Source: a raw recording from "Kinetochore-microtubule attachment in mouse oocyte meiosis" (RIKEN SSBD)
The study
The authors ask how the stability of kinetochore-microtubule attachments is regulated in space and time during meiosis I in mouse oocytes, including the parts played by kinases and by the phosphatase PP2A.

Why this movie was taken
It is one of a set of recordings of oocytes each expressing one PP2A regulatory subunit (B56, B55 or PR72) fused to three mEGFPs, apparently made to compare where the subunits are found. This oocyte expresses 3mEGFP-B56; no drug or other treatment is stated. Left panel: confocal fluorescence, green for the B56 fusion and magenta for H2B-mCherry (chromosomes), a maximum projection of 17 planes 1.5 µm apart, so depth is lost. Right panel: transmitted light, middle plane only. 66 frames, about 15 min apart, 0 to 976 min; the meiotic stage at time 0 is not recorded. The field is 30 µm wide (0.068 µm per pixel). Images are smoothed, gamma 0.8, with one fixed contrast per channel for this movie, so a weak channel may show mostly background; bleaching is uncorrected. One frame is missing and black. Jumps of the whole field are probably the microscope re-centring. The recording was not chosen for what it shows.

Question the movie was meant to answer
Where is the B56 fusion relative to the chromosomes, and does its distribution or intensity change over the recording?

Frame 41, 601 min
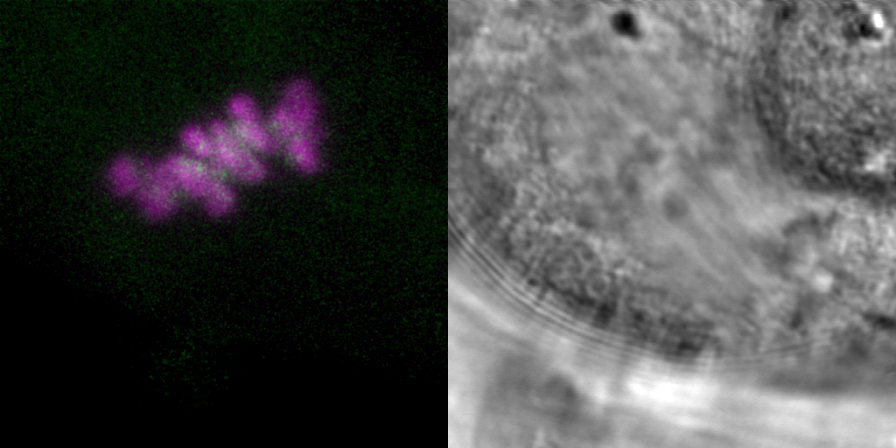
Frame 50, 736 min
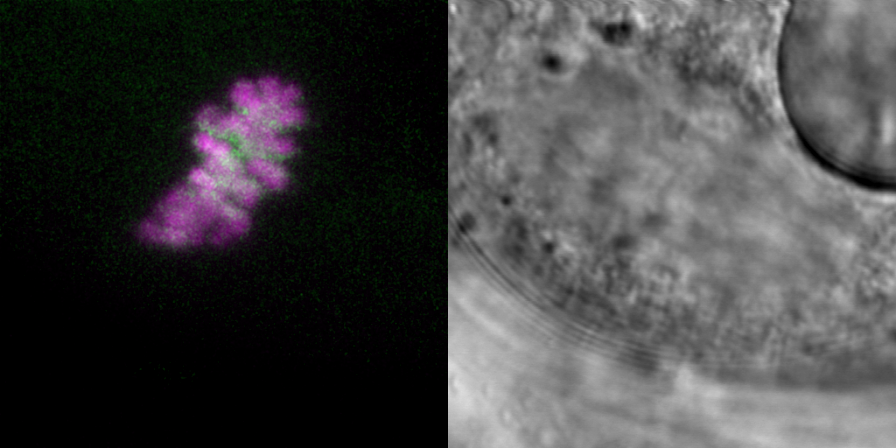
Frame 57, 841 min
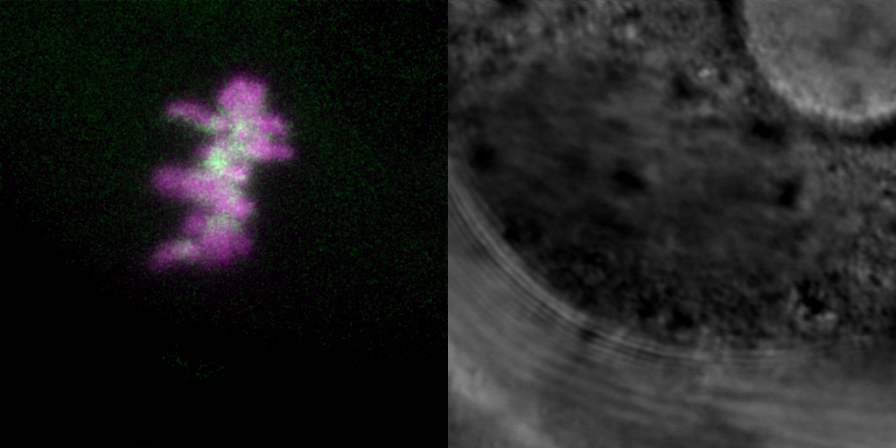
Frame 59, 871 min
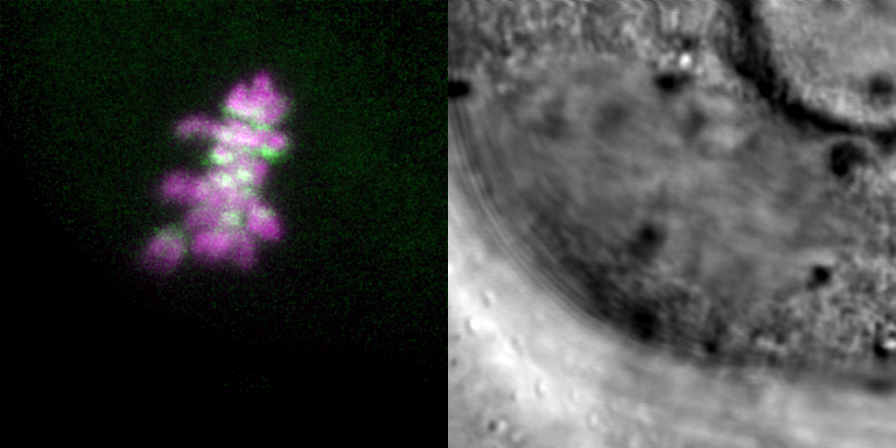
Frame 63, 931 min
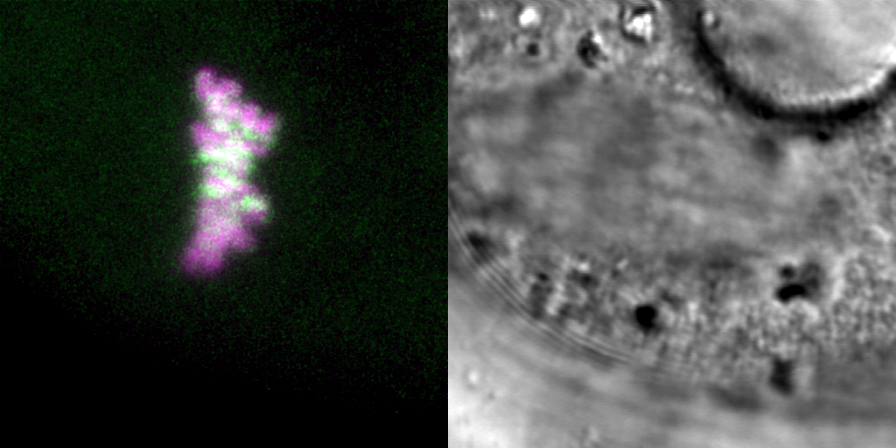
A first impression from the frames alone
PP2A-B56 keeps building up on chromosomes during the arrest and passes its meiosis I peak. Seen: from plate formation at 601 min to 931-976 min, 3mEGFP-B56 on the plate rises about threefold, and about twofold relative to H2B-mCherry, while the diffuse pool does not rise with it; it then levels off. Known: Sgo2, which recruits PP2A, returns at high levels by metaphase II in other mouse oocytes, yet cohesin there was reported not to be robustly protected (PMC12436617). Inference: PP2A-B56 is recruited slowly for hours after alignment, perhaps to stabilise attachments during a long arrest. Bleaching would work against the rise. Tilt, overlap, or continued synthesis or folding of the fusion could add to it. A sibling B56 oocyte shows the rise and a B55 oocyte does not.

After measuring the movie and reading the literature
PP2A-B56 tag builds up on meiosis II chromosomes
In two of four mouse oocytes carrying a tagged form of the phosphatase subunit B56, the two with both a second-division chromosome plate and a signal that could be resolved, the tag gathered on that plate for about six hours and ended above its first-division level; whether the natural protein does this is untested.

What could not be tested comes first. No endogenous staining, receptor perturbation, mEGFP-only control or original z-planes are available, so cause and function are open. The rise is seen in 2 of 4 B56 oocytes opened.

PP2A-B56 is known to build up on kinetochores in meiosis I; that is what the accessible abstract of the source says. This movie continues into a stable metaphase II-like plate. After anaphase I the fusion nearly leaves the chromosomes (ratio to H2B 0.02 or less, frames 31-33). It returns from about 496 min, passes its late meiosis I maximum of 0.21, and levels off near 0.7. The reader's threefold rise and twofold relative rise are reproduced from frame 41 (2.8x, 1.8x), though about half the change comes earlier. L10 does the same, 0.18 to 0.47 with a meiosis I maximum of 0.05.

Two B56 oocytes do not show it. L15 has no meiosis II plate and fading signal. L20 has a plate but no clear enrichment; its diffuse signal also hides the meiosis I dots, so it cannot count as a clean negative. One B55 oocyte with a clean plate stays near zero, with a marginal late drift.

Could projection make this? In part. With plate aspect and area held constant the slope falls about 16%, to 0.046 +/- 0.005 per h in L24 and 0.041 +/- 0.005 in L10. Adding H2B density halves it in L24 (0.026 +/- 0.009) and leaves 0.035 +/- 0.010 in L10. It stays positive, but its size is uncertain. The diffuse ring also rises about 1.3x in both oocytes, so the reader's statement that the diffuse pool does not rise is only approximately right. Continued synthesis of the fusion may contribute.

The pattern differs between divisions: dots at bivalent ends in meiosis I, a central stripe and chromosome bodies in meiosis II. Further outward spread with time is supported in L10 and weak in L24 once geometry is held. 'Passing the meiosis I peak' is therefore true of the bulk ratio and sum, not shown per kinetochore.

The stripe fits Sgo2, reported between kinetochores at metaphase II; that link is inference. Attachment stabilisation is untested, and attachments are reported stable already at late prometaphase II. The nearest opened paper, PMC12436617, gives Sgo2's return. Published endogenous PP2A falls in later ageing, the opposite direction. What remains new is a time course of the fusion in two oocytes. The source's full text and Figure S3 were not readable.

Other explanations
1. Property of the expressed fusion (continued translation or maturation, excess binding to chromatin): about 40% as a contributor, 20% as the whole cause. For: diffuse signal rises about 1.3x in both oocytes; signal spreads over chromosome bodies; no endogenous data. Against: ratio rises 1.8x and 2.7x; one B55 fusion oocyte does not coat chromosomes; L20, with the highest displayed diffuse signal of the B56 movies (gain differs by movie), shows no clear coating.
2. Geometry and maximum projection: contributes (about 16% of slope from aspect and area, up to half in L24 with H2B density); under 7% as the whole cause, since the slope stays positive in both oocytes.
3. Sick or ageing cells: about 10%. For: large vacuole-like bodies beside the plate in L24 and L10. Against: spindle and plate persist; failing L15 shows no signal.
4. Bleed-through, autofluorescence or display scaling: under 3% (frame 30, polar body, fixed contrast within a movie).

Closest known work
Nearest, opened: PMC12436617. Same: says Sgo2, the PP2A recruiter, leaves at meiosis I exit and returns at high levels by metaphase II. Differs: the PP2A staining in the passages I read is early against late prometaphase I; I found no B56 time course in the arrest there.
PMC7072534 (opened), review of the source result: PP2A-B56 accumulates at kinetochores in metaphase I. Same kind of slow build-up, other division and pattern.
PMC8013787 (opened): Sgol2 between kinetochores in metaphase II oocytes. Same place as the central stripe; not B56.
PMC5612927 (opened): states Sgo2-PP2A is still recruited in meiosis II. Presence known, kinetics not.
PMC8967304 (opened): endogenous PP2A falls over 6-12 h of post-ovulatory ageing while SGO2 rises. Opposite direction for PP2A, in a later window.
PMC6680117 (opened): attachments stable from late prometaphase II.
PMC11442388 (opened): Aurora B/C move to the inner central region by metaphase II. Different protein.
PMC6398977 (not opened; abstract): B56 isoforms split between Sgo2 and BubR1.
Left as new: the time course of a B56 fusion through the first hours of the arrest, its plateau, and its level above meiosis I, in two oocytes.

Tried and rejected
Bleed-through (frame 30, polar body). Bleaching (would lower green; H2B does not fall). Plate tilt, area and H2B density as the whole cause (regression, fixed-size region, wide mask and near-ring all keep a positive slope in L24 and L10). Diffuse rise as the whole cause (too small). My earlier claims withdrawn: that the L24 diffuse pool is flat and that aspect is similar early and late in both oocytes. L20 re-measured by component, no clear enrichment. A clear spread onto arms is not secured in L24 after geometry correction.

